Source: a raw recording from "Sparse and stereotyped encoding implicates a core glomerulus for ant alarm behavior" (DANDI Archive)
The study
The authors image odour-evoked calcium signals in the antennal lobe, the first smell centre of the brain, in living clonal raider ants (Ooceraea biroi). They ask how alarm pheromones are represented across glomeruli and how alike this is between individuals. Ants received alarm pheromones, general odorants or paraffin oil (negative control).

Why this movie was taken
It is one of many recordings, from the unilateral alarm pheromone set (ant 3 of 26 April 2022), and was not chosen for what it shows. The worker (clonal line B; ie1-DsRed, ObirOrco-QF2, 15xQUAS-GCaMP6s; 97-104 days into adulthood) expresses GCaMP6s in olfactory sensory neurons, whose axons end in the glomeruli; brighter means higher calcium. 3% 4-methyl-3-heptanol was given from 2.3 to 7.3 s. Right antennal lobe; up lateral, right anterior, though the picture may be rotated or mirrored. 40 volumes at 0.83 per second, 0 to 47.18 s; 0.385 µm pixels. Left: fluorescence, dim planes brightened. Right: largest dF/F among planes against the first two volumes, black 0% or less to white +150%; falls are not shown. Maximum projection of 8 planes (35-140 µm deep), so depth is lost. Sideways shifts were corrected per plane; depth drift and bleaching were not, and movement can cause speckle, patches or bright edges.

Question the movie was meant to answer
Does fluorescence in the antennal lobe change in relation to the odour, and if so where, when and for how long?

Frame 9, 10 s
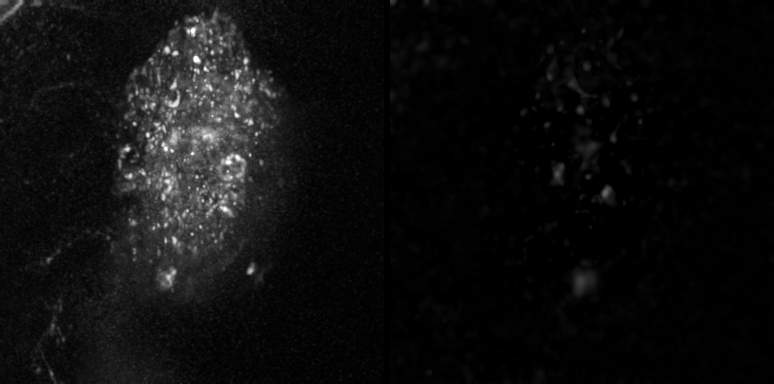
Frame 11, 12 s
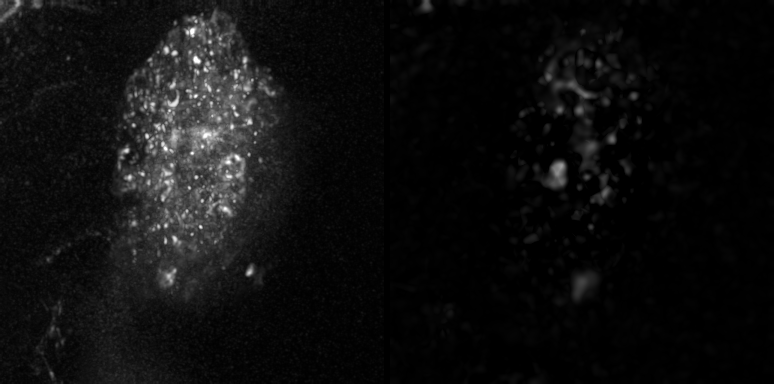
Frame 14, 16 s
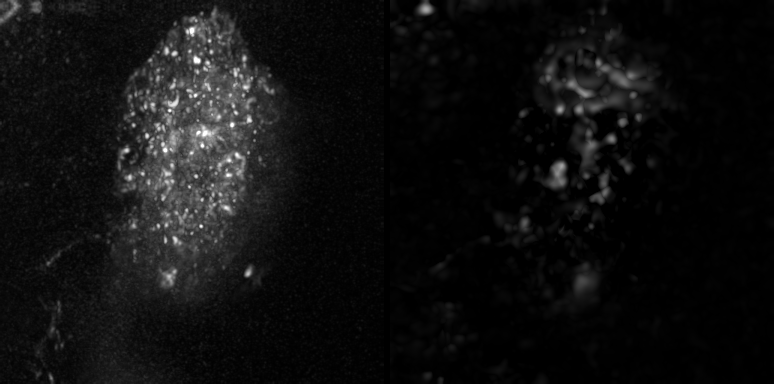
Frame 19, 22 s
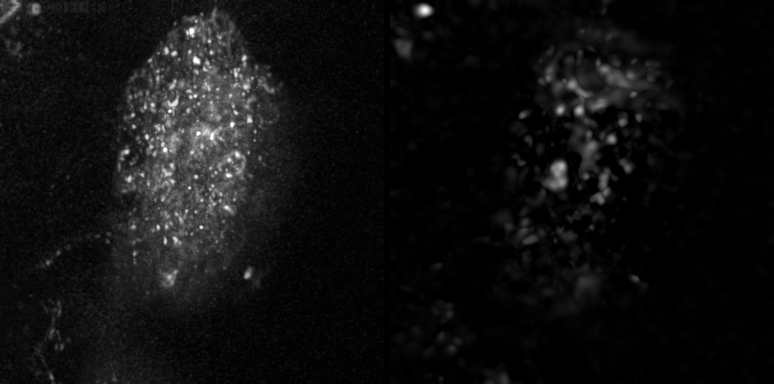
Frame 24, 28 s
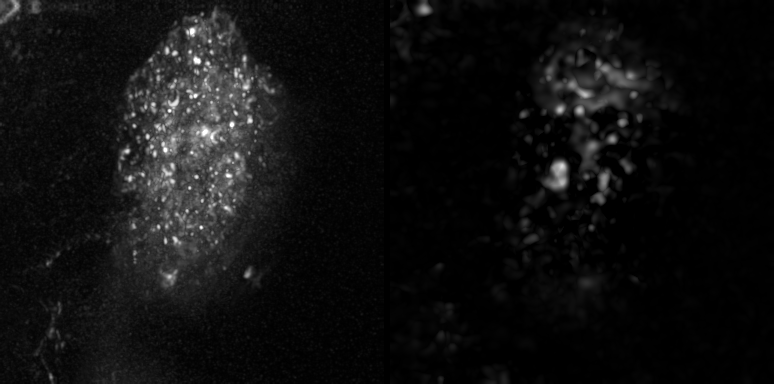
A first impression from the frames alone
A medial glomerulus probably responds late and stays active long after the alarm pheromone pulse. In the frames the patch is dark at 7 s, appears at 8 s just after the 2.3-7.3 s pulse, is compact and bright from 10 to 16 s, loses its compact shape at 22 s and is only haze by about 34 s. It keeps rising while the mid-lobe and lateral signals collapse (8 to 10 s) and hardly changes when they return (12 s), so whole-tissue movement explains it poorly. Earlier notes report the same place and delay in a repeat, and no such rise with 6-methyl-5-hepten-2-one. GCaMP6s decay alone should not last more than 20 s. Inference: lingering odour at the antenna, prolonged receptor-neuron firing, slow presynaptic calcium clearance, or rebound at odour offset. The cause of the timing is open.

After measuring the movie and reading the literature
Medial glomerulus answers alarm alcohols; lateness probably ordinary
A small spot at the medial end of the ant's smell centre brightened after an alarm-pheromone alcohol in all 5 recordings opened (4 ants) and faded over tens of seconds, but its late start is probably mostly a delay of the odour delivery, which was not measured and could not be checked within this ant's own alcohol trials.

Missing tests first: no paraffin oil movie, vapour record, varied pulse length or single planes were available, and this ant's alcohol trials contain no second transient lobe site against which to time the medial one.

Receptor-neuron axons end in glomeruli of the ant antennal lobe, and a glomerulus brightens as odour drives it. The first reader picked out a medial patch that lit up just after a 4-methyl-3-heptanol pulse and stayed bright. The patch is real: about 8 µm across, flat to 7.3 s, clearly up at 8.5 s, half its peak at 26.6 s and nearly gone by the end. Raw fluorescence steps up by 40%, which 0 of 719 other lobe regions match. Bright neighbours only fade and sideways shifts are under a pixel. The projection over planes 15 µm apart could turn a depth shift into brightening, but return to baseline and repetition make that unlikely.

It was present in 5 of 5 alcohol recordings from 4 ants, matched by position, and absent in the one ketone recording, from the same ant. One ketone trial is thin evidence of selectivity.

The lateness is probably ordinary, at about 65%. The companion paper from the same laboratory treats frames 1-5 as before typical responses and frames 9-14 as the peak, which is the timing seen here. In one other ant, three stable sites rise at frames 8-12 against 9 for the medial one; in the 4-methyl-3-hexanol ant the medial site precedes most others, though movement clouds them. Against this, in rec_16003221 two stable sites lead the medial one by two to three volumes; in rec_16003188 one site leads slightly in raw fluorescence; some sites in three alcohol and ketone movies rise at frames 3-5, as responses or as movement. A lag specific to this glomerulus is therefore not excluded. Nor is an offset response: two ants are already rising in frame 7, but a volume lasts 1.2 s and may run past valve closure.

The persistence is seen; its cause is untested. Lingering vapour, lasting firing and slow presynaptic calcium would look alike. Calcium in fly receptor axons can last about 40-90 s after a 5 s odour, with a delayed store-dependent component, so such persistence is known in kind.

The source paper was not readable. The companion attributes an alcohol-responsive glomerulus to it, and whether this is that one stays open. What remains is a reproducible alcohol response at a medial site, with timing that is probably ordinary.

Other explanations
1) Glomerulus-specific slow onset, about 20%. For: two stable sites lead in 1 of 4 ants, rec_16003221. Against: in rec_16003188 the medial site is not later than three stable sites; movement at frames 6-7 of rec_16003221 may have hidden the medial spot. 2) Offset (rebound) response, about 10%. For: half-rise is within about 0-2 s of nominal valve closure in 5 of 5. Against: in rec_15996159 it is already about 40% in frame 7 and in rec_16003188 14-19%; but frame 7 may be scanned from 7.26 to 8.47 s, just after closure, so this is weak. The companion's peak window shows that such timing is usual across glomeruli. Pulse length was not varied. 3) Depth drift, movement or projection artefact, about 4%. For: strong drift elsewhere, correlation with the first volumes falls to 0.87; both panels project over planes 15 µm apart and a glomerulus moving between planes would brighten. Against: return to baseline, same place and time in 5 recordings, 2 of 3,631 raw-fluorescence ROIs match. 4) Air-flow response, about 2%. Against: absent in one ketone trial of the same ant; paraffin not available. 5) Lingering odour as cause of the decay: plausible, untested, compatible with the best explanation.

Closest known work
Nearest: PMC11265976 (opened): same species, transgene, method and pheromones; few, recurring alarm glomeruli; analysis windows imply responses typically start after frame 5 and peak at frames 9-14; slower decline to 3-hexanone in PG_b of old ants. Left as new: only that a medial-end site, not matched to a named glomerulus, shows this course at 3% alcohol; possibly it is one of the named ones. PMC3226658 (opened): Drosophila receptor-axon terminals, 5 s odour; delayed second calcium component from intracellular stores, responses about 40-90 s. Differs: fly, aequorin, general odours. PMC6581506 (opened): Drosophila receptor-axon calcium sustained on long timescales compared with firing; long or repeated stimuli. PMC2841603 (opened): carpenter ant projection neurons; peaks sometimes several hundred ms after a 1 s stimulus, return over several seconds; other neuron type and timescale. PMC9941220 (abstract only): clonal raider ant alarm pheromone and behaviour, no imaging stated.

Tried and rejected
Bleed from bright neighbours: rejected, they fade steadily. Sideways movement: rejected, shifts under 1 px. Mid-lobe and lateral signals of the main movie as latency reference: rejected, they rise from frame 3, dip and never return; the blind search then left no other qualifying lobe site in either alcohol trial of this ant. My earlier use of the ketone site (x=242, y=165) and of a rec_15996159 site (x=257, y=105) as latency references: withdrawn as weak; the first has a noisy pre-rise and no return in dF/F, the second is flat in raw fluorescence. My earlier argument that a rise by 7.3 s excludes an offset response: withdrawn, one volume lasts about 1.2 s. The 33 qualifying sites of rec_15996159 probably include movement and are not counted as responses. Decay fits for jittery movies are rough only. Depth realignment and single-plane traces: impossible from the projected file.

